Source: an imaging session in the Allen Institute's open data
# A creeping eye passes one picture from cell to cell in deep visual cortex

For 80 seconds a mouse stood in place while one photograph flashed in front of her, over and over. At first one neuron in her primary visual cortex answered the flashes strongly. About five seconds in, it fell almost silent, while a second cell that had already begun to respond carried on. Through the next minute the second cell faded and the first came partly back. The photograph had not changed. Her eye had jumped by about eight degrees and then crept slowly back.

This went on all hour. In this patch of cortex, eye position predicted the typical cell's response to a familiar picture better than pupil size, running or elapsed time did. It accounted for part of the cells' apparent unreliability, and it made some pairs look like rivals. When the pictures stopped, most cells quietened and a handful carried the activity.

## The circuit and the experiment

Primary visual cortex holds a map of the retina. Each excitatory neuron responds to particular features within a limited patch of that map, its receptive field. Layer 4 receives the main input from the thalamus, and layer 5 sends output to other cortical areas and to structures below the cortex. The 105 excitatory cells described here lay in one plane 375 µm deep, around the border of those two layers, in a 131-day-old female mouse.

The cells made the calcium indicator GCaMP6f and were imaged 31 times a second. Activity is given as the percentage rise in fluorescence (ΔF/F). A flash response is the average rise over a third of a second, so it is smaller than the peaks in the traces. The mesh of axons and dendrites between the cells, the neuropil, also glows. Its estimated contribution was removed from each cell, and it is treated here as a separate, pooled signal.

The mouse was head-fixed on a running disc. A picture appeared for 250 ms every 750 ms, and she earned water by licking when it changed to another of eight natural scenes. Licking too early postponed the change, which is how one picture came to last 80 seconds. She had seen these scenes in 20 earlier sessions. The hour-long task was flanked by five minutes of grey screen on each side, and a short film, shown ten times, ended the session. She worked only fitfully. She caught 22 of the first 34 changes but just 1 of the last 163, and she ran for only 9% of the task. Most of what follows therefore describes a resting animal.

The basic responses were ordinary. They began about 80 ms after a flash and peaked near 300 ms. Forty-one cells, called picture-driven below, reliably gave more than 2% ΔF/F to at least one picture, and 13 gave more than 5%. In 25 of the 41, no second picture reached half the best response. Sparse responses to familiar pictures are also known from the upper layers in this task (Garrett and colleagues, eLife, 2020). The other cells were not simply blind, since 19 of those 64 responded repeatably to the film.

## The eye creeps, and cells take turns

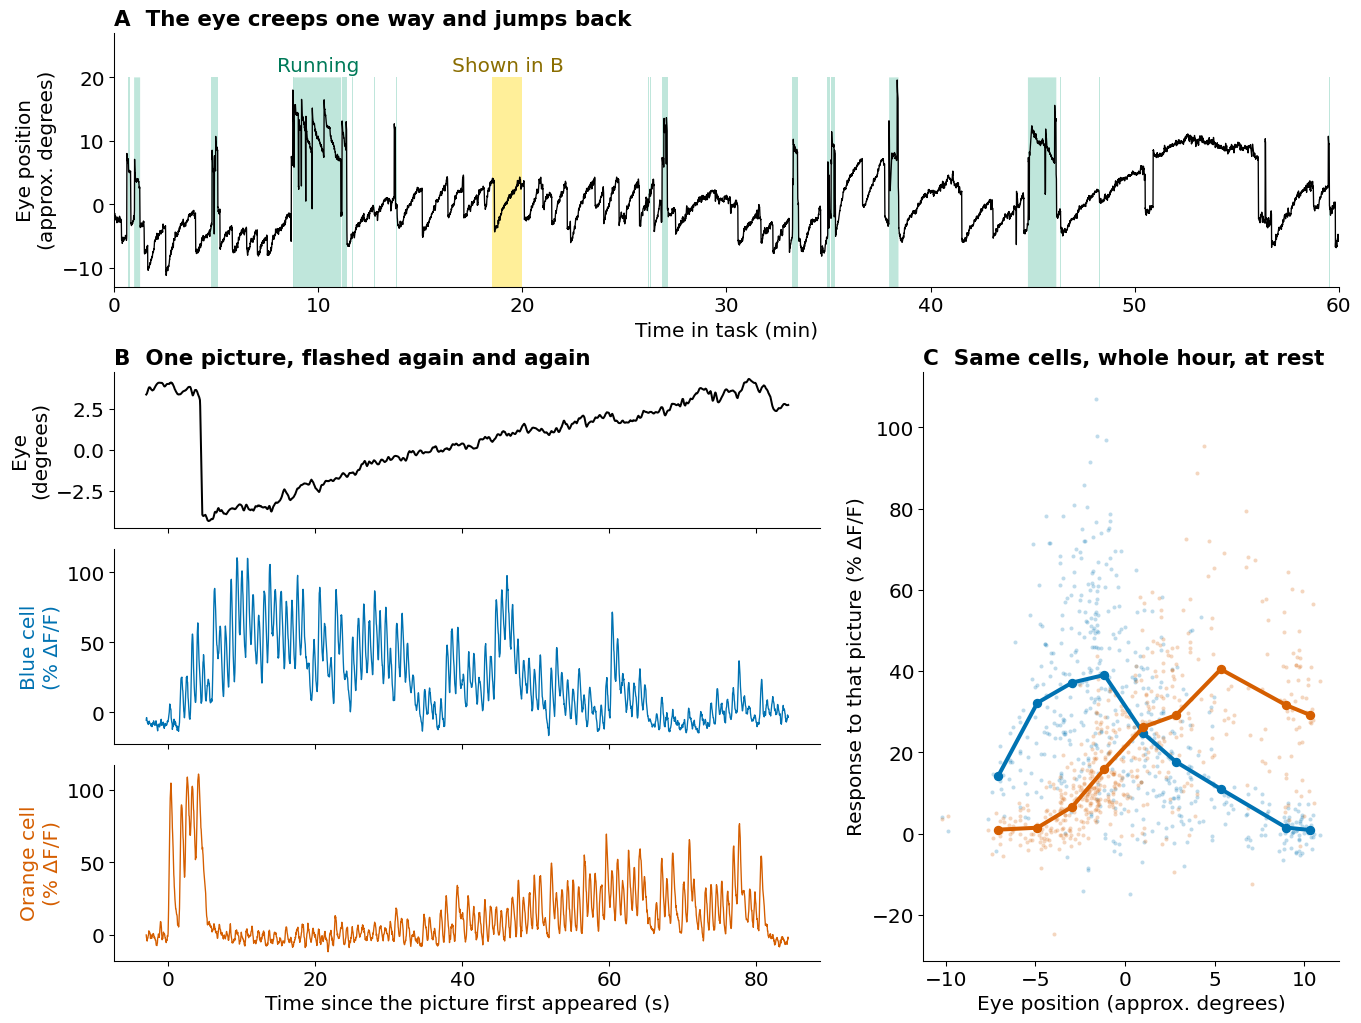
At rest the eye traced a sawtooth (panel A). It crept horizontally at about 5.5° a minute, in the same direction in 43 of 45 long pauses between jumps. These pauses typically lasted about 50 seconds. A rapid jump, or saccade, of about 5° then reset the eye; 44 of the 51 saccades made at rest went against the creep. Resting positions spanned about 17°, or 13° without one five-minute stretch late in the task. When the mouse ran, the eye sat about 10° from its usual place. These angles are estimates from an uncalibrated eye camera and could be off by a third.

Panel B shows the episode described at the start. After the saccade, the eye crept through about 6°. Over that stretch the blue cell's response fell from 39% to 10% ΔF/F while the orange cell's rose from 5% to 25%. Seen alone, the first would pass for a cell that adapts and the second for one that sensitises. Yet the same relation to eye position held throughout the hour (panel C). The orange cell gave about 1% with the eye 5° to one side of centre and 40% with it 5° to the other.

Head-fixed mice are known to make saccades, which can accompany attempted head turns (Zahler and colleagues, eLife, 2021). The cause of the creep is unknown. One guess is that the brainstem circuits that hold the eye in place let it slide toward a resting position.

## Eye position matters more than arousal

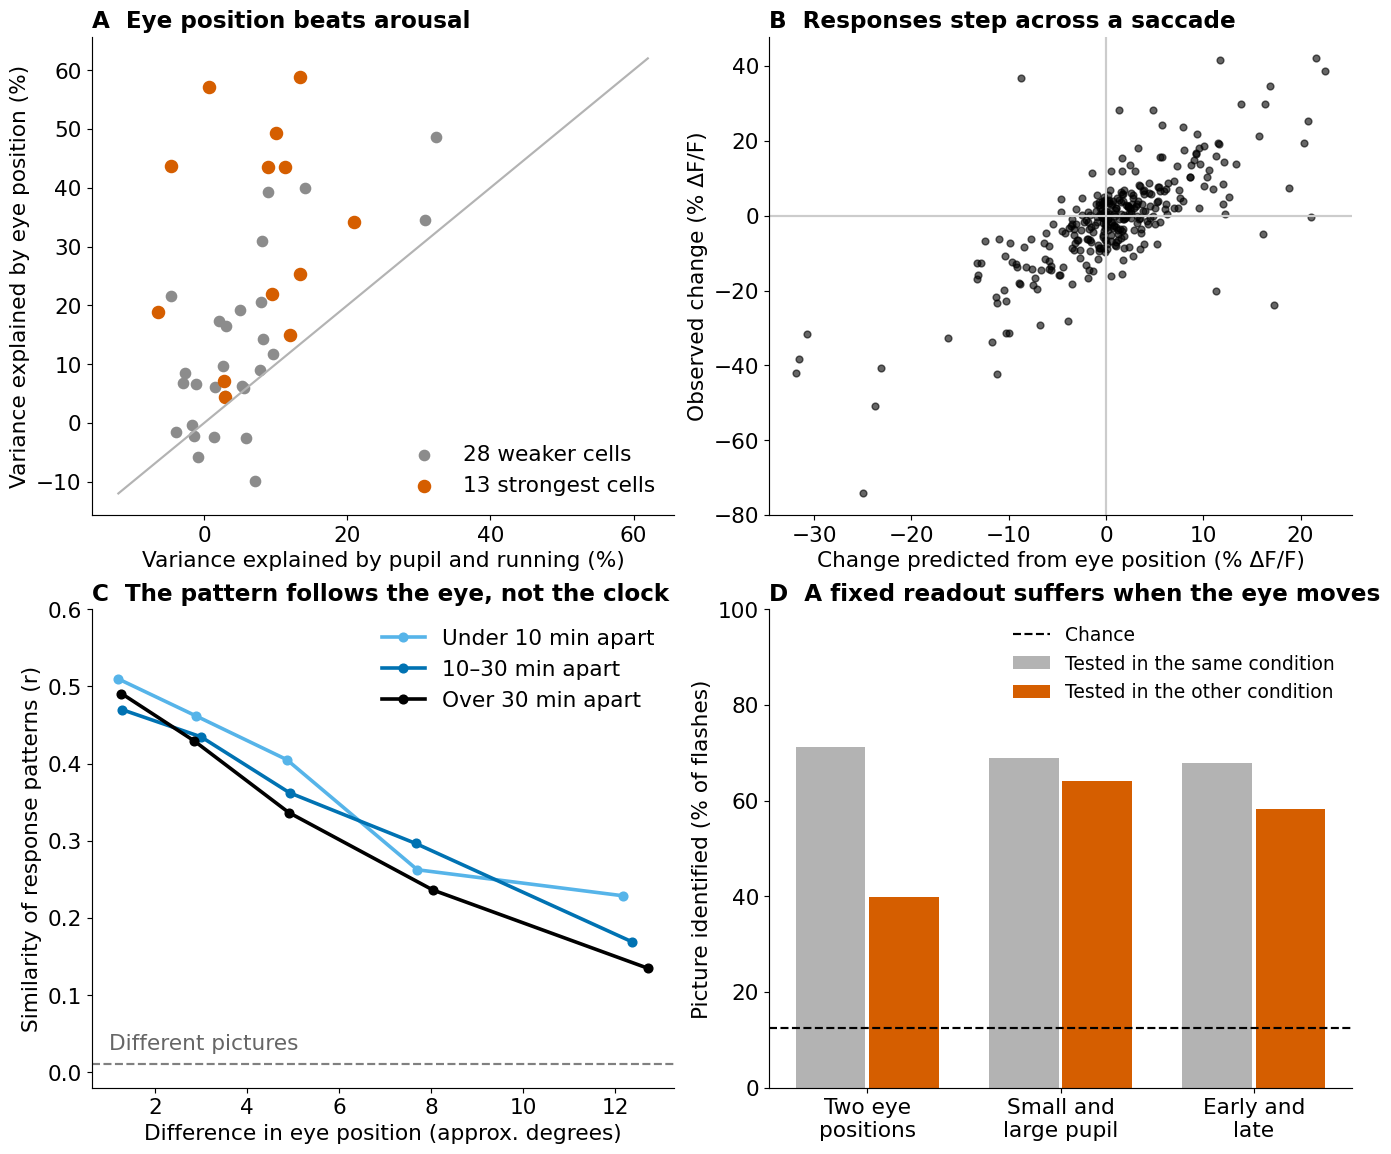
Of the 41 picture-driven cells, 33 depended on eye position more than they did on any time-shifted copy of the eye record. In the median cell, horizontal and vertical eye position predicted 15% of the flash-to-flash variance in the response to its preferred picture, on trials held out for testing. Pupil size and running together predicted 5%. In the 13 strongest cells the figures were 34% and 9%, and eye position reached 59% in one of them (panel A).

The usual rivals do not account for this. With the mouse at rest, eye position still predicted 8% in the median cell, while arousal predicted under 1%. Time in the session predicted nothing. Eye position added 8 percentage points beyond arousal, time, repetition and movement of the brain combined. The neuropil around the same cells barely depended on it, at 1%.

Saccades provide a natural experiment, because they move the eye abruptly while the picture stays the same. Across 75 of them, the eye-dependent cells changed their responses as their behaviour in other trials predicted (correlation 0.76; panel B). Where a change of more than 5% ΔF/F was expected, it went the right way in 104 of 112 cases. Both rises and falls occurred, and they were present on the first flash after the jump.

The probable mechanism is simple. Turning the eye slides the picture across the retina, carrying an edge or texture into one cell's receptive field and out of another's. The alternative is a signal about eye position that turns each cell's gain up or down, but that should scale all of a cell's responses in the same direction. In ten cells, the same eye displacement strengthened the response to one picture and weakened the response to another. One went from 6% to 20% for one picture while dropping from 10% to nothing for a second. A cell slipping out of focus could not do that either. Receptive fields were not mapped, so the retinal explanation remains an inference.

Eye position is not the whole story. Eight cells showed no clear dependence on it, and most of the variance in most cells remains unexplained. Running, or the arousal that came with it, also seemed to matter. At similar eye positions the average response across all cells nearly doubled, from 0.43% to 0.82% ΔF/F, though the resting trials in this comparison came mostly from that one late stretch.

## The population pattern is stable in time but tied to the eye

Each picture evoked its own pattern across the 105 cells. Two showings of the same picture, each averaged over its run of flashes, gave patterns that correlated at 0.49 when the eye positions were within 2° of each other. The correlation fell to 0.17 when they were more than 10° apart, against 0.01 for different pictures (panel C above). Single flashes were far noisier but showed the same threefold fall, from 0.15 to 0.05. Time mattered much less. With the eye matched, showings less than ten minutes apart correlated at 0.51, and showings more than half an hour apart at 0.49.

This could matter to a neuron downstream. A fixed weighted sum of the cells, trained with the eye to one side, identified the picture on 71% of single flashes, where chance is 12.5%. With the eye about 8° away it managed 40% (panel D). Switching between small and large pupil cost only five points, and switching between early and late in the session about ten. The information survived, however: a readout trained across all eye positions also scored 71%.

These cells thus appear to report local features on the retina, and twenty sessions with the same eight pictures had not made them indifferent to position. Other work shows that changes in behavioural state can pass for slow drift in the cortical code (Sadeh and Clopath, eLife, 2022). In this mouse, and within one hour, the direction of the eye was the larger source of apparent instability.

## The eye makes some cells look like rivals

Cells that prefer the same picture might be expected to have strong and weak trials together. Among 115 such pairs, the correlation from flash to flash ranged widely, from −0.38 to +0.60. Eight pairs were clearly opposed, below −0.1, as though they inhibited each other.

Once eye position was accounted for, no opposed pair remained, and 110 of the 115 were positively correlated, with a mean of about 0.1. Accounting for arousal, or for a time-shifted eye record, did not remove the opposition. Most of the apparent rivals turned out to be nearly independent. The two cells in the first figure were the most striking exception, going from −0.19 to +0.29. They preferred different eye positions, but at any given position they tended to rise and fall together. The tightest group, three well-separated cells that shared one picture, kept correlations of 0.34 to 0.48. Correlation did not depend on the distance between cells.

Shared variability here therefore has at least two sources. The moving eye pushes a pair together or apart, presumably depending on where their features lie in the picture. Beneath that is a weak common fluctuation, about half of which was shared with the neuropil. The rest could come from shared input or from excitatory connections between similarly tuned cells. The recording cannot tell these apart.

## The neuropil marks a change more than the tuned cells do

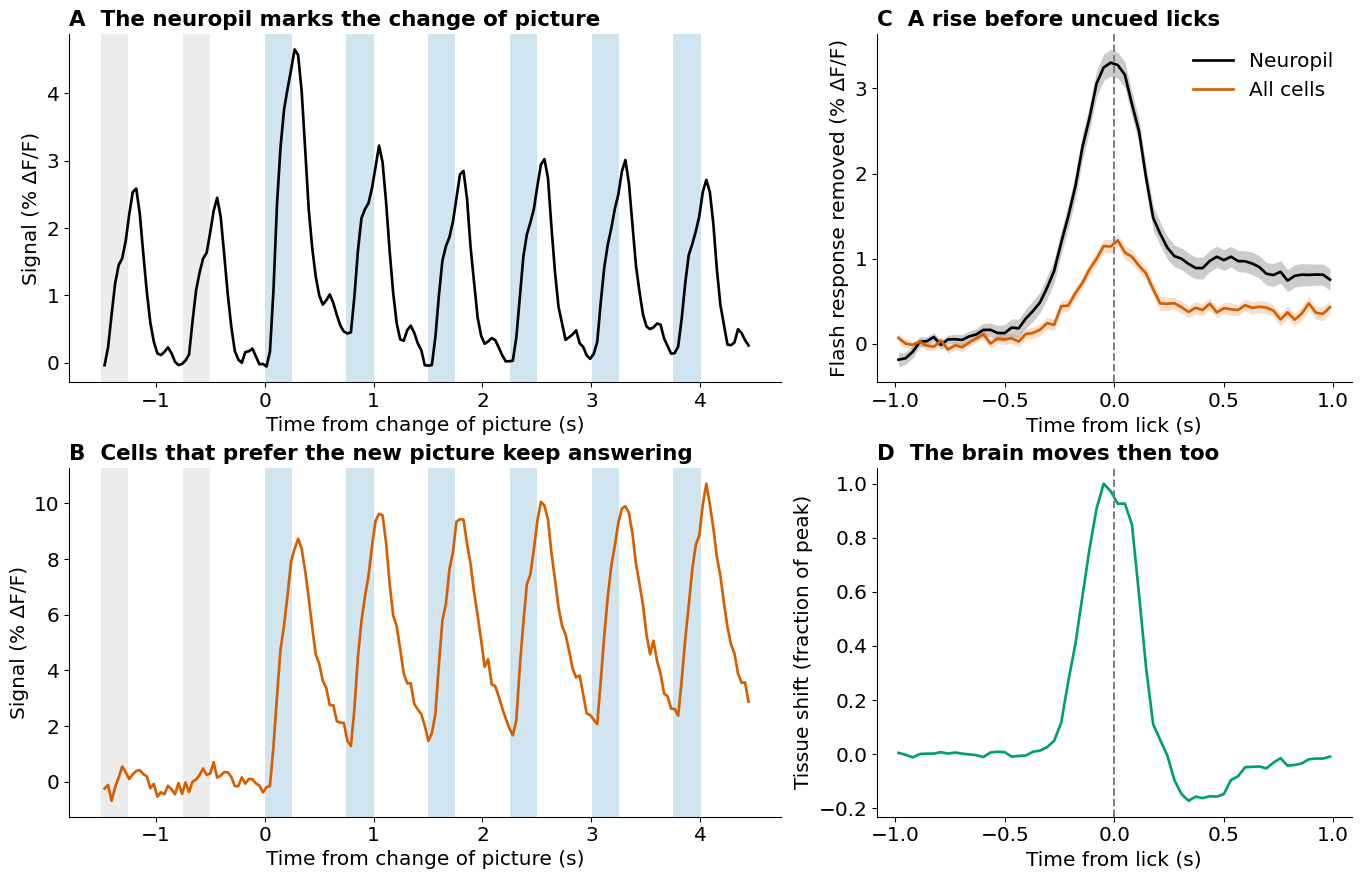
The task asks the mouse to notice a new picture, and the neuropil marked that moment clearly (panel A; blue bands are flashes of the new picture). It rose by 3.8% on the first flash and by 1.9% on later repeats. The drop was complete by the second flash. The response also halved when the mouse ignored the change, so licking and reward do not explain the drop.

The cells tuned to the new picture adapted much less (panel B). Their rise on the fourth to eighth flashes was 80% of the first, and about 100% after allowing for calcium left over from the preceding flash. With that allowance, four of the 41 weakened significantly and three strengthened. The remaining 64 cells resembled the neuropil, falling to 40% of a very small first response.

A plausible reading is that a new picture briefly recruits many weakly driven cells and fibres. Synaptic depression or inhibition then removes them and leaves the well-matched cells responding. There are two cautions. Picking cells by their average response favours those that keep responding, and the small signals of the other cells may include leftover neuropil.

This was also the first session in which flashes were occasionally left out. The 180 gaps evoked nothing like a flash response in the neuropil, and only three cells became more active during them. Inhibitory VIP cells are known to ramp up in such gaps (Garrett and colleagues, 2020). These excitatory cells showed little sign of surprise, even on first meeting them.

## Fluorescence rises a quarter of a second before a lick

The mouse began 198 bouts of licking when the picture had not changed. About 250 ms before her tongue touched the spout, fluorescence began to climb above the usual flash response (panel C). It peaked at contact, at 3.3% in the neuropil and 1.2% in the average cell. Seventy cells rose significantly and almost none fell. The rise was similar wherever the lick fell in the flash cycle.

Some of this may be mechanical. The brain shifted under the microscope with nearly the same time course, starting about 210 ms before contact (panel D), and a small rise in almost every cell is what an optical artefact could produce. The 21 licks made at the grey screen moved the brain little and brought no clear rise, whereas jolts at rest with no recorded lick brought a full-sized one. But part of it looks like real firing. Large calcium transients that outlasted the movement began 85 times in the third of a second before the 198 bouts, against 42 expected, and they came from 34 different cells.

The likeliest source of that firing is a widespread signal that accompanies the start of a movement, whether or not it is a lick. Nothing here shows that it causes the lick. The neuropil responded more to caught changes than to changes missed at rest in the same part of the session, 5.4% against 3.2%, and the rise before the lick could account for about half of that gap. The cells identified the new picture equally well in both outcomes, on 84% of catches and 81% of all misses. Her many misses therefore probably reflect motivation or processing beyond this patch of cortex.

## On a grey screen, a few cells take over

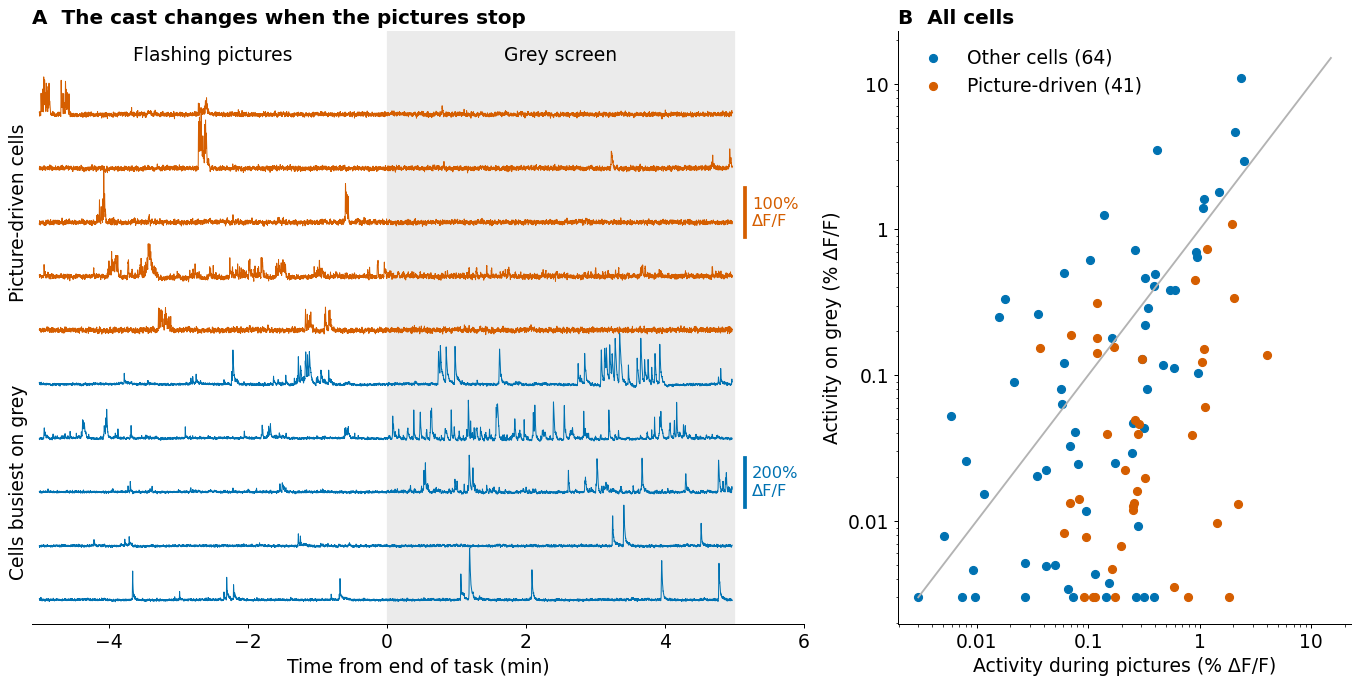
About 70 of the 105 cells were quieter without the pictures. Yet total activity, counting only transients well above the noise, was about 85% of its level during the task: two-thirds of that level before the task and slightly above it afterwards. Three cells held the total up, supplying nearly half of it on grey against a tenth during the task. The 41 picture-driven cells supplied 53% of the activity during the task and only 12% on grey, and 36 of them became quieter (panel B, where the least active cells are drawn along the bottom).

Just ten cells supplied 73% of the grey-screen activity, and eight of those were not picture-driven. The trait partly lasted: five or six of the ten busiest cells before the task were again among the ten busiest an hour later, where chance would give one. The busiest cells produced irregular transients that reached 230% ΔF/F (panel A). Their large transients were about twice the size of those in picture-driven cells. They were active during the task too, at roughly half the level, and five of them ranked among its ten busiest cells. They were nearly independent of one another, with a mean correlation of 0.02.

The groups that pictures drove together did not reassemble on grey. Pairs sharing a preferred picture correlated at 0.024, and other pairs at 0.022. During the film, the same pairs did show a modest excess, 0.074 against 0.047. Their partnership seems to need visual input, although ten minutes of grey screen could easily miss rare joint events in such quiet cells.

The cells busiest on grey had outlines about a quarter larger in area than the picture-driven cells. Large, spontaneously bursting pyramidal neurons are a known feature of layer 5, so one guess is that this plane cuts through two populations. One is quiet until the right feature lands on the right piece of retina, and the other bursts with no picture at all. The recording does not establish cell types, and size is weak evidence, because larger outlines were less noisy and showed more activity during the task as well.

## How far this reaches

All of this comes from one plane in one mouse, whose eye may have wandered more than most. About half the outlines counted as cells were small or irregular, and some may be pieces of dendrite. The dependence on eye position is the firmest result, because it held on withheld trials, at rest, across single saccades and in 19 of the 23 picture-driven cells with large, round bodies. The contrast in adaptation, the signal before licks and the two populations are more tentative. For the cells recorded here, a repeated picture was a repeated stimulus only when the eye was in the same place.

